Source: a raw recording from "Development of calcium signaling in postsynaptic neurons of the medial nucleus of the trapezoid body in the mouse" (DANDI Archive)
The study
The authors image calcium in MNTB neurons, auditory brainstem cells each driven by a giant glutamatergic synapse (the calyx of Held), in slices from mice aged one day to three weeks. Hearing starts at about day 12. Receptor agonists or trains of electrical stimuli are given.

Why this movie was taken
It is one of many recordings comparing ages and receptors; it was not chosen for what it shows. Slice from a female mouse, postnatal day 21. The drug is recorded as NMDA (agonist of NMDA-type glutamate receptors), but the file was named DHPG (a group I metabotropic glutamate receptor agonist) when acquired, so this is uncertain. Drug times and doses are not stored. Left: widefield GCaMP fluorescence (brighter when calcium rises), fixed contrast, not corrected for bleaching. Right: dF/F against the first 40 s, smoothed, roughly corrected for bleaching using the last 40 s; dark grey is no change, black -3.4%, white +10.3%. Motion is not corrected: paired light and dark edges suggest tissue movement, slowly darkening cells may be bleaching, and horizontal bands or uniform shifts may be optical. 100 frames, about 6 s apart (every second raw frame), 0 to 594.7 s; pixels binned 4x4. Scale not recorded.

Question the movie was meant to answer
Does calcium in MNTB neurons change during the recording with agonist at this age, and if so when and in which cells?

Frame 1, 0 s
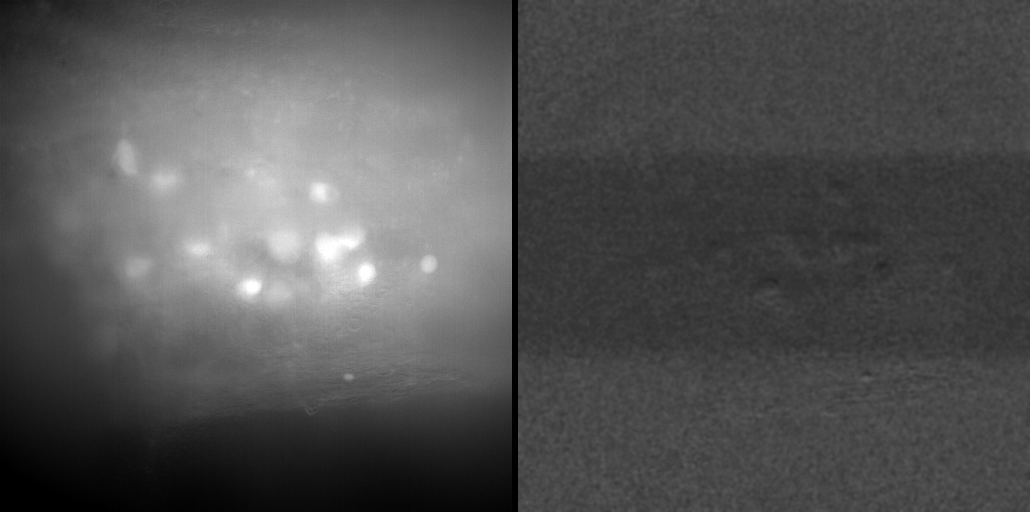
MNTB principal neurons are round auditory brainstem cells, each driven by one calyx of Held that wraps its soma and fires it almost one-for-one through fast AMPA receptors. The neurons then deliver precisely timed glycinergic inhibition to neighbouring nuclei. Calcium can enter them through NMDA receptors and voltage-gated channels, or leave internal stores when group I mGluRs generate IP3; buffers and pumps clear it. Published work disagrees about NMDA receptors after hearing onset: one study describes a developmental decrease in expression, another reports currents that are maintained but faster, with GluN2A/2C subunits (both cited in PMC5541344). An NMDA response at P21 is therefore possible, though magnesium block at rest would limit it. An mGluR response could be slower and depend on stores. Because the drug's identity is uncertain, response shape alone may not reveal which pathway acted.

About a dozen compact somata stand out now, clustered within diffusely glowing tissue that probably combines out-of-focus cells and neuropil. Their unequal GCaMP brightness may reflect expression, depth or resting calcium. Some very bright cells could be unhealthy: in cortical slices, injured, calcium-loaded neurons look filled with GCaMP and do not join network activity (PMC11232372). The neurons appear to be at baseline, as none shows a clear soma-filling dF/F rise. The faint light-dark pairs at a few central somata fit slight tissue movement, and the straight-edged dark band crosses cells and neuropil alike, so it is optical rather than a calcium drop.

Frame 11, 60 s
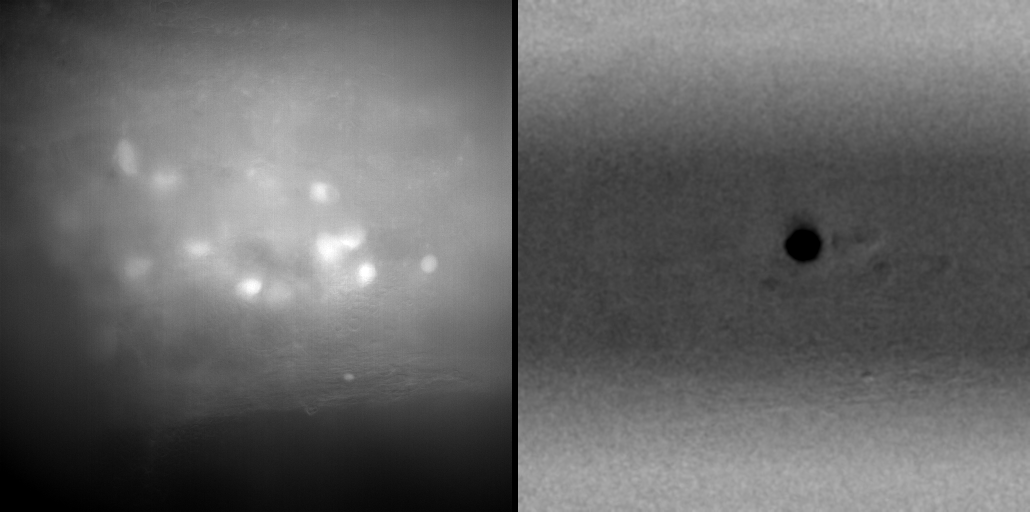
One central MNTB neuron is losing its GCaMP signal, while its neighbours stay close to baseline. The broad, softly bright soma beside the brightest cluster has dimmed only slightly at 42 s, but has lost a third of its glow above the surroundings by 48 s, over half by 54 s and about two thirds by 60 s. The dF/F deficit fills the whole soma without a matching bright side, and the tissue has moved by only about one percent of a soma's width, so movement does not explain it.

The likeliest cause is membrane rupture in an unhealthy cell. Soluble GCaMP draining through a hole would fall by a steady proportion, as this signal does at about a third every 6 s, whereas bleaching would be gradual and shared. A fall from a high resting calcium is also possible. No brightening precedes the loss, although a torn membrane should admit calcium; the indicator may already have been saturated in an overloaded cell, or a brief flash may have fallen between frames. Nothing here shows an excitotoxic agonist response.

The other neurons show only slight movement edges. The bright outer bands come and go across tissue and empty background alike, so they are optical. No agonist-evoked calcium rise is evident yet.

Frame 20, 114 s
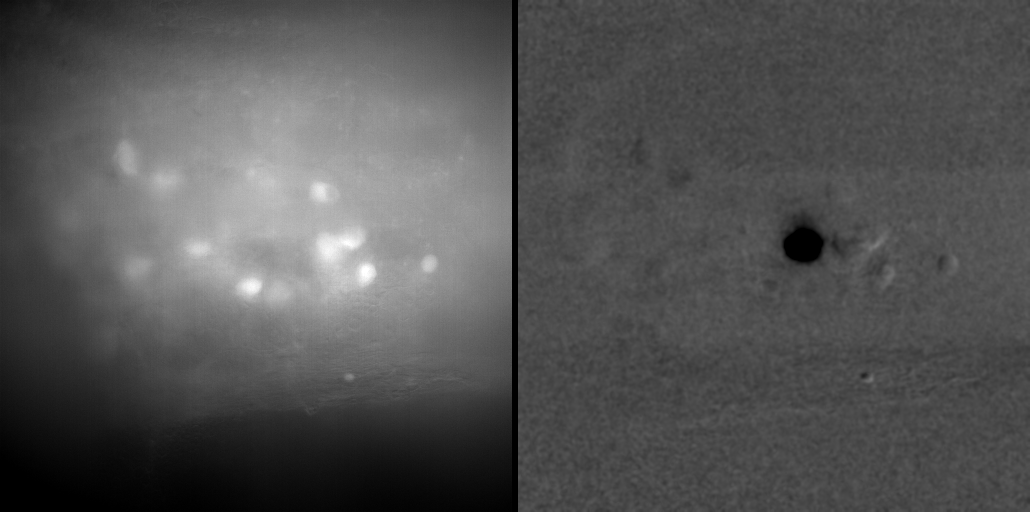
The MNTB neuron that was losing its GCaMP signal now empties completely. About a third of its glow remained at 60 s; this keeps shrinking by a steady proportion and is within a few percent of the surroundings by about 100 s, with no recovery by 114 s. Such a smooth fall to the level of the neuropil favours irreversible loss of cytosolic indicator over a brief calcium dip, although a lasting fall in calcium is not strictly excluded. The dim fringe on one side of it may be a proximal process that lost indicator too, or simply the missing blurred light of the soma.

The other MNTB neurons still show no agonist-like calcium rise; none brightens across its whole soma between 60 and 114 s. The soft soma beside the elongated one becomes slightly darker from about 78 s, and the elongated one is faintly darker by 114 s. Bleaching or a small focus change probably explains this better than calcium extrusion. The bright cluster and its outlying neighbour develop stronger paired light-dark edges, so the tissue is probably drifting slowly. Either the agonist has not yet reached these cells, or their response is too small to detect here.

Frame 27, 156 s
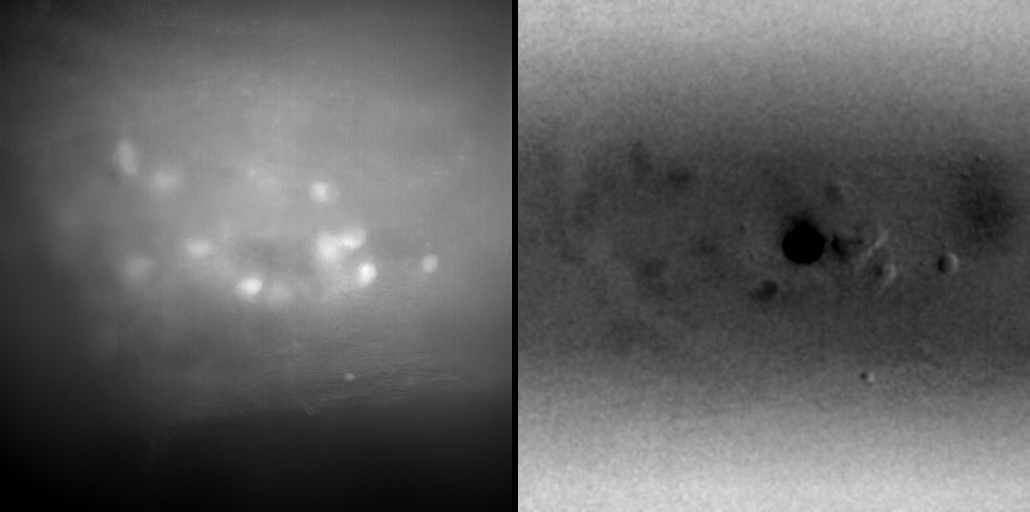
The MNTB neurons still give no sign of agonist-driven calcium entry or store release; no soma brightens as a whole through 156 s. Instead, the somata dim together: between 114 and 156 s each remaining soma loses roughly 4-9% of its starting glow above the surroundings, most of them faster than in the previous two minutes. The compact soma diagonally below the lost neuron shows this most clearly in dF/F, with fainter deficits in the soft and elongated cells. These deficits survive at 150 s, when the wide optical band nearly vanishes before returning, so they belong to the tissue. A small focus change is the likeliest cause, because the slice starts drifting sideways at the same time, fine tissue texture softens and the neuropil dims too, while the cell-free bath does not. Steady bleaching should not accelerate like this; a shared fall in resting calcium is possible, but nothing here singles it out.

A diffuse dark patch appears in the neuropil beyond the outlying neuron, where no distinct soma is seen; a tissue-depth or optical change is likelier than synchronized calcium loss. The lost neuron has not recovered after some 100 s, further favouring permanent loss of indicator.

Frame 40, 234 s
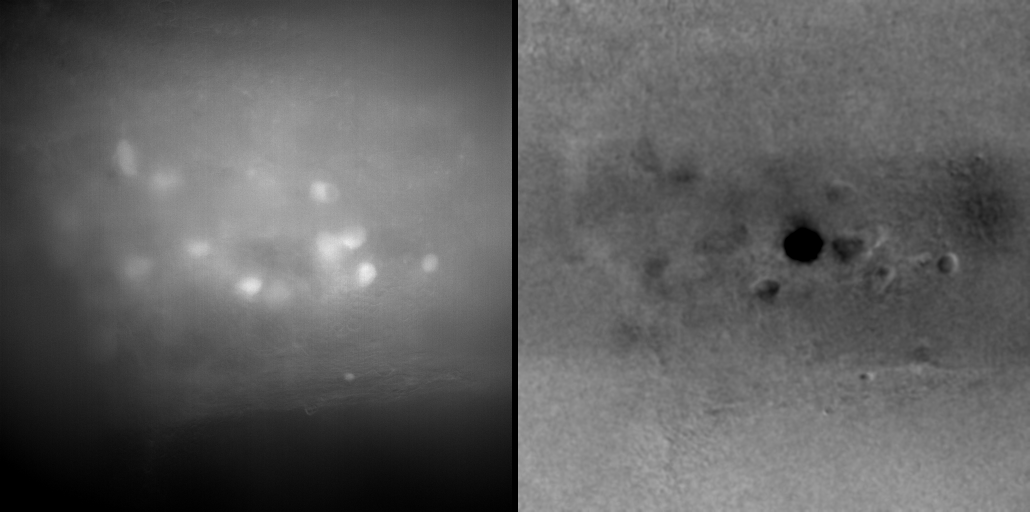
The MNTB neurons still produce no detectable agonist response: no soma brightens as a whole between 156 and 234 s, as calcium entry or store release would make it do. This is a telling interval, because in another NMDA recording of this series at P21 about half the brightest somata rise above their surroundings by roughly 1.5-2% of their fluorescence from about 165 s, while none does here. Drug timing is not stored, so arrival at the same moment is only likely. The tissue and the bath together gain about 1% around 228-234 s, too uniform to be neuronal. The light rims that sharpen around 222 s, on the compact soma diagonally below the lost neuron and elsewhere, are paired with dark sides. They coincide with ripples along the fibres at the tissue edge, so the slice probably shifted briefly; by 234 s most of this relief has eased. A change in bath flow could do this, but nothing shows that drug arrived then.

When the optical band weakens at 234 s, small deficits remain in several somata. The part of the bright cluster nearest the lost neuron has lost about a fifth of its starting glow, against 5-11% in its cluster neighbours, so a slow loss specific to that cell is possible. Bleaching or focus drift still explains the other deficits better than a coordinated fall in resting calcium. The lost neuron remains dark after about three minutes, as expected if its indicator has escaped for good.

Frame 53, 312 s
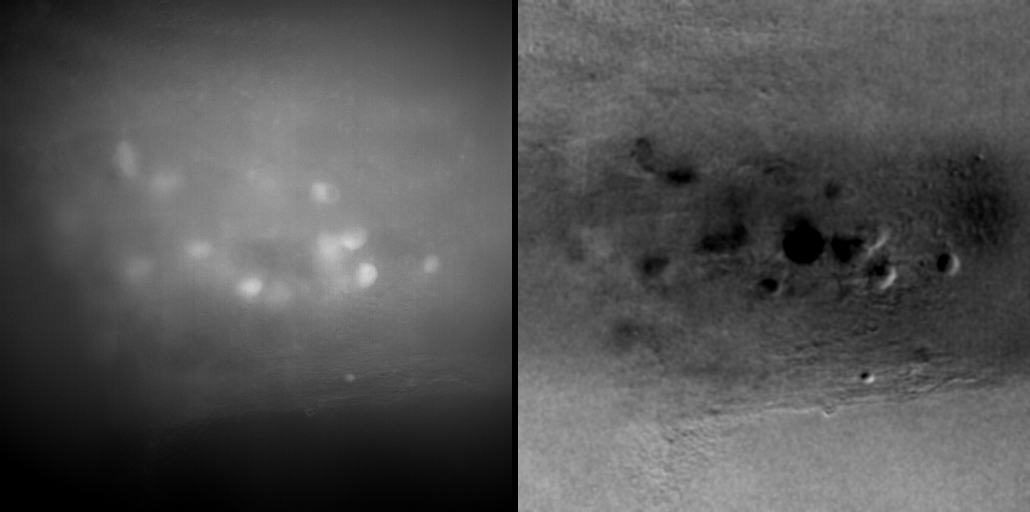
The MNTB neurons still show no agonist-evoked calcium rise through 312 s. Instead, apparent deficits deepen in several somata at once. The compact soma below the lost neuron, the soft soma and the soma on the far side of the lost neuron from the bright cluster change most; the last was barely dark at 234 s and is plainly so by 276 s, together with some adjoining neuropil. At 288 s the optical band spreads until the background is nearly even, yet these deficits remain, so they belong to the tissue. The cluster cell nearest the lost neuron has also faded further, to about two thirds of its starting glow by 312 s, which is more than its cluster neighbours.

Over the same period, the bright cluster, the outlying neuron and the edge fibres develop stronger light-dark relief, mostly with the same side bright. This points to renewed slice drift, probably with some focus change, which along with bleaching could dim somata without any fall in calcium. A shared decline in resting calcium is not excluded, but the accompanying movement makes it a weaker reading. The bright crescents are edges, not filled somata, so they are not calcium responses. The lost neuron stays dark, more than four minutes on.

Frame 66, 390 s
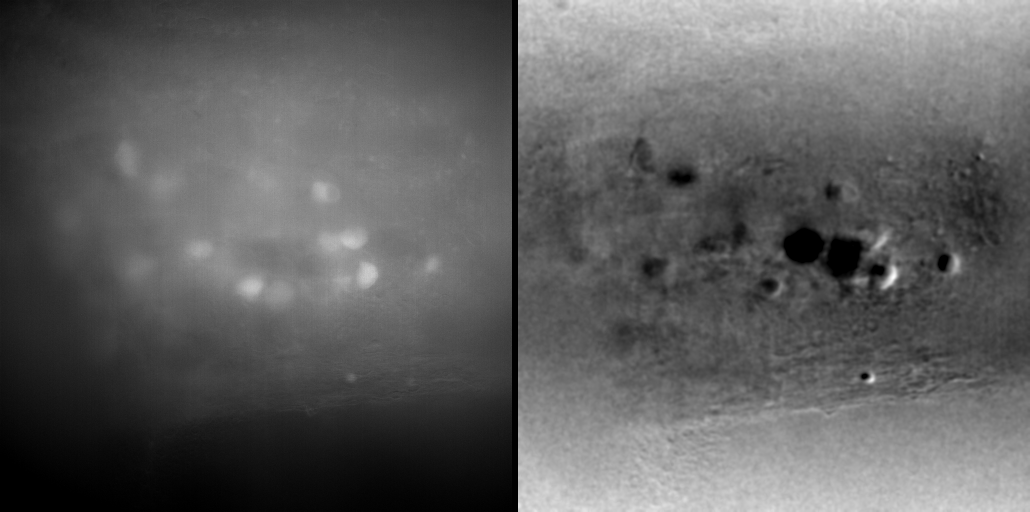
A second MNTB neuron is now losing most of its GCaMP signal: the soma in the bright cluster nearest the first lost neuron. Already down to about two thirds of its starting glow at 312 s, it begins to fall steeply by 318 s, drops to about 40% by 336 s and a quarter by 366 s, and is still fading at 390 s, when less than a fifth remains. A patch at the upper edge stays bright, either leftover indicator or an overlapping cell. With no bright side to match, drift alone is a poor explanation. Leakage through a failing membrane is the likeliest cause, about half as fast as in the first cell; falling calcium or a focus change cannot be excluded. No calcium rise precedes the steep fall, so nothing ties it to agonist.

Elsewhere the somata move in opposite directions. The far-side soma, the dim soma next to the compact one and the upper cell of the bright cluster regain about 4-6% of their starting glow, roughly half a percent of fluorescence, while the soft and outlying cells keep fading and the soft one blurs. This mixed pattern fits a slice tilting or changing depth better than calcium rising in some neurons, although a slow, small rise in those three is not excluded.

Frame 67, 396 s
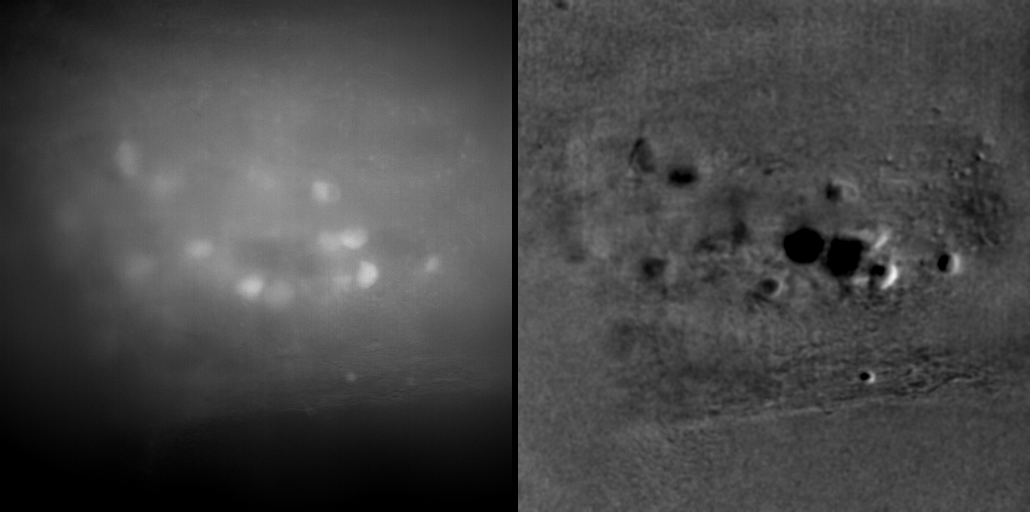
The MNTB neurons do not visibly change their calcium in these six seconds. The bright outer bands vanish across tissue and cell-free background together, far too uniformly to be a neuronal response, and the even field gives a cleaner view of the cells. No soma brightens as a whole, so the banding was not hiding an obvious agonist response at this moment.

Both neurons that lost GCaMP signal keep sharply bounded, soma-filling deficits. This supports a local loss in each cell, probably of cytosolic indicator through a damaged membrane, though it cannot by itself separate leakage from a lasting calcium fall. The weaker deficits in the soft, elongated and compact somata also persist, still consistent with bleaching or focus drift.

The outlying neuron, the lower cell of the bright cluster and a small body near the edge fibres all stay bright on the same side, as expected from displacement rather than a response. The slice has not moved as a rigid unit, however: the outlying neuron has shifted more than three times as far sideways as the somata at the opposite end of the nucleus, so the tissue is stretching or tilting.

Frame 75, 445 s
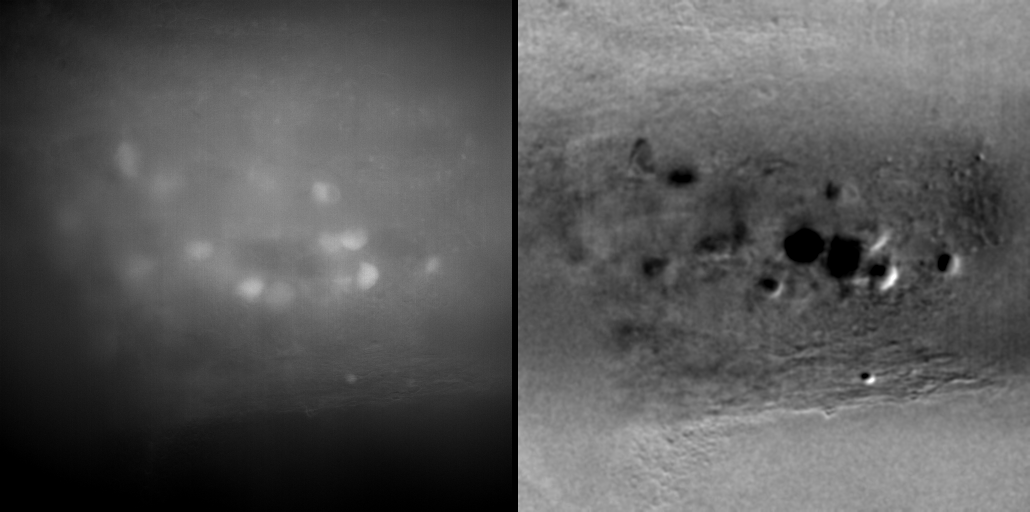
The MNTB neurons still show no agonist-evoked calcium rise: through 445 s, no soma brightens across its whole area. What changes is the slice's position. From about 426 s the tissue slides toward the slice margin, the edge fibres gain relief, and by 445 s the bright side of the small body among them has swung toward that margin. The compact soma diagonally below the first lost neuron brightens as a crescent on that same side and darkens on the opposite one. Much of this shading is displacement, but when the cell is followed as it moves its glow has still fallen by about a quarter since the start, as in most of its neighbours, so bleaching and focus drift also contribute. The small gains seen earlier in the far-side soma and the dim soma next to the compact one partly reverse during this slide, which supports a position or focus effect over calcium. Swelling or bath flow could move the tissue, but neither is shown here.

The two neurons that lost GCaMP signal keep filled, sharply bounded deficits while this drift changes direction, which argues further against motion as their cause and fits lasting indicator loss. The second reached its floor, about an eighth of its starting glow, by about 414 s and does not recover. The outer brightening at 420 and 445 s includes cell-free background and nearly vanishes in between, so it is optical.

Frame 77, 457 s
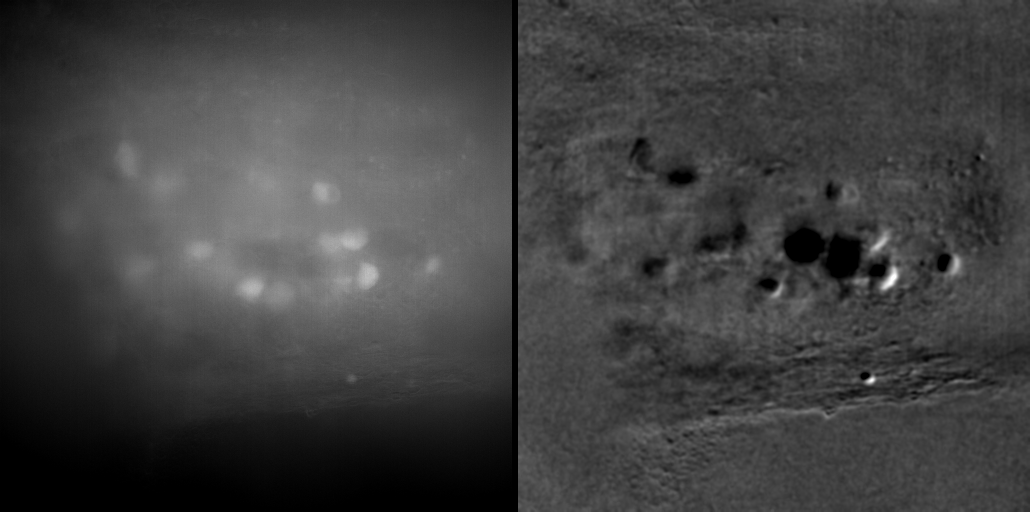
The MNTB neurons do not visibly change their calcium over these 12 s. At 457 s the bright outer bands disappear from tissue and cell-free background together, within one frame, so this is optical and not a fall in calcium across the slice. Under the more even field, no soma brightens as a whole and the neuropil shows no diffuse rise, so the bands were not masking an obvious agonist response here.

The two neurons that lost GCaMP signal remain dark throughout their somata, still best explained by indicator escaping through damaged membranes. The soft and elongated cells keep their weaker deficits, which therefore belong to the tissue; bleaching, focus drift or a modest fall in resting calcium could each contribute. The crescents on the compact soma, the bright cluster and the outlying neuron hold the same orientation, suggesting the slice has paused in its displaced position.

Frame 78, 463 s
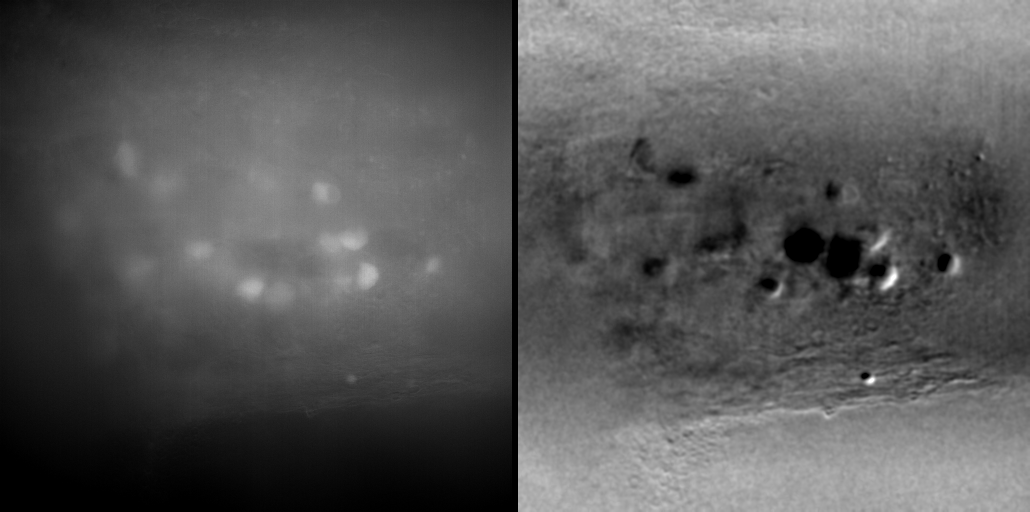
The MNTB neurons do not visibly change their calcium in these six seconds. The broad brightening on both sides of the nucleus covers the cell-free bath beyond the slice margin as strongly as the tissue, so it is the optical band returning. An agonist acting on neurons should instead brighten somata or neuropil where the receptors are, and no soma fills with signal here.

The two neurons that lost GCaMP signal keep the same filled outlines whether the band is present or absent, as expected if their cytosolic indicator has gone. Both sit at the floor of the dF/F scale, so any further slow loss would not show. The crescents on the compact soma, the lower cell of the bright cluster, the outlying neuron and the small body among the edge fibres keep their size and direction, so the slice is still displaced but not moving noticeably.

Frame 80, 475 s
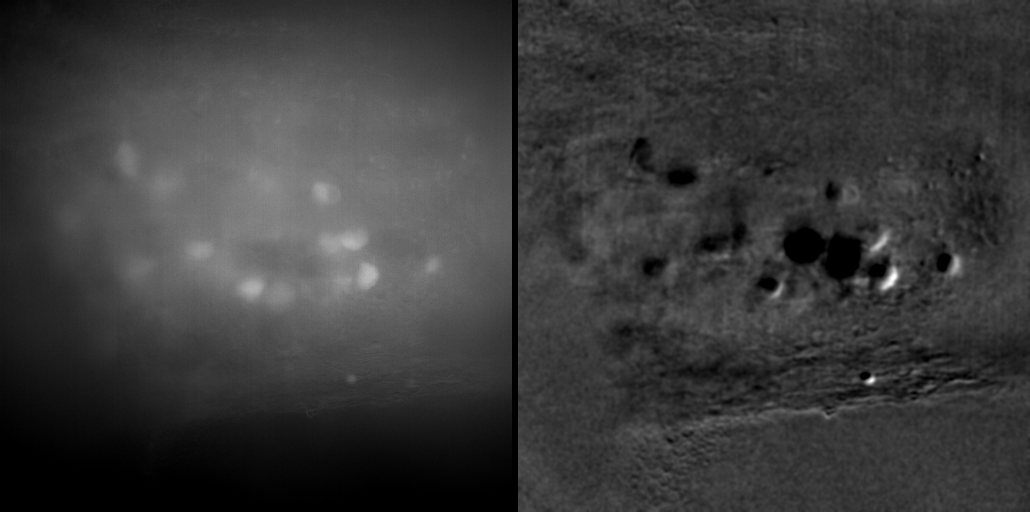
The MNTB neurons do not visibly change their calcium over these 12 s. The tissue and the cell-free bath beyond the slice margin lose their outer brightening together between 469 and 475 s, so the optical band has dropped out again. Under the evened field no soma brightens as a whole, and the neuropil shows no diffuse rise of the kind a bath-applied agonist could produce.

This view also helps with the neuropil. The strong contrast between the outlying neuron's surroundings and the outer field fades with the band, but a diffuse deficit of about 1.4% relative to neuropil across the nucleus stays the same with the band on or off. That part therefore belongs to the tissue, as does a weak, streaky deficit alongside the edge fibres. In both places slice displacement or a small depth change is likelier than calcium leaving the axons and dendrites.

The two neurons that lost GCaMP signal stay dark, and the crescents on the displaced somata keep their direction, so neither recovery nor further clear drift is evident.

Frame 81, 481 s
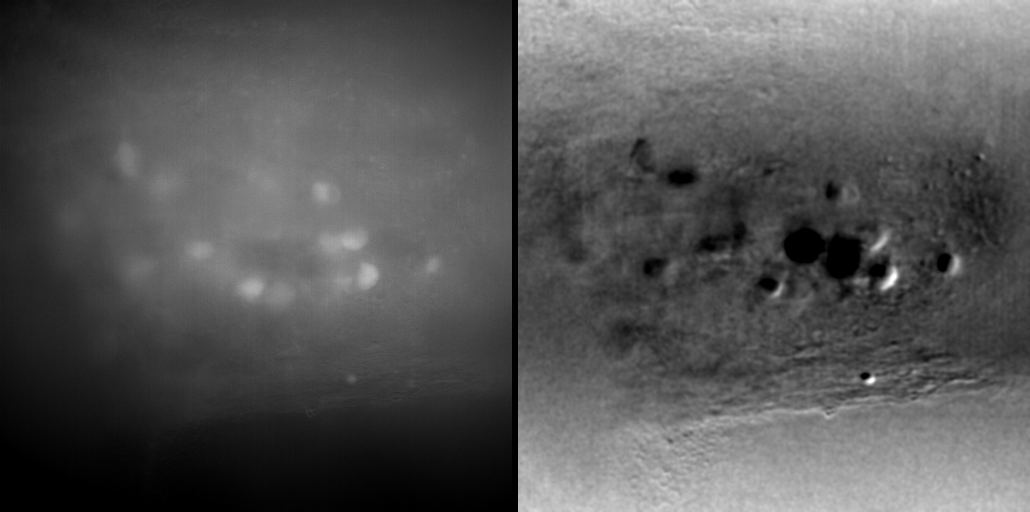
The MNTB neurons do not visibly change their calcium in these six seconds. The outer brightening returns over tissue and cell-free bath alike, so it is the optical band again and not neuronal activity. Within the nucleus no soma fills with signal, leaving no evidence of NMDA-receptor calcium entry or mGluR-driven store release. A rise of a percent or so could still be hidden, because the band shifts the background by more than that and out-of-focus glow dilutes each cell's dF/F.

The two neurons that lost GCaMP signal stay dark within unchanged outlines. The lower cell of the bright cluster, close to the second of them, still has a dark side paired with a bright crescent rather than a filled deficit. Indicator loss therefore shows no sign of spreading to it, and its shading still fits a displaced slice that is not moving noticeably.

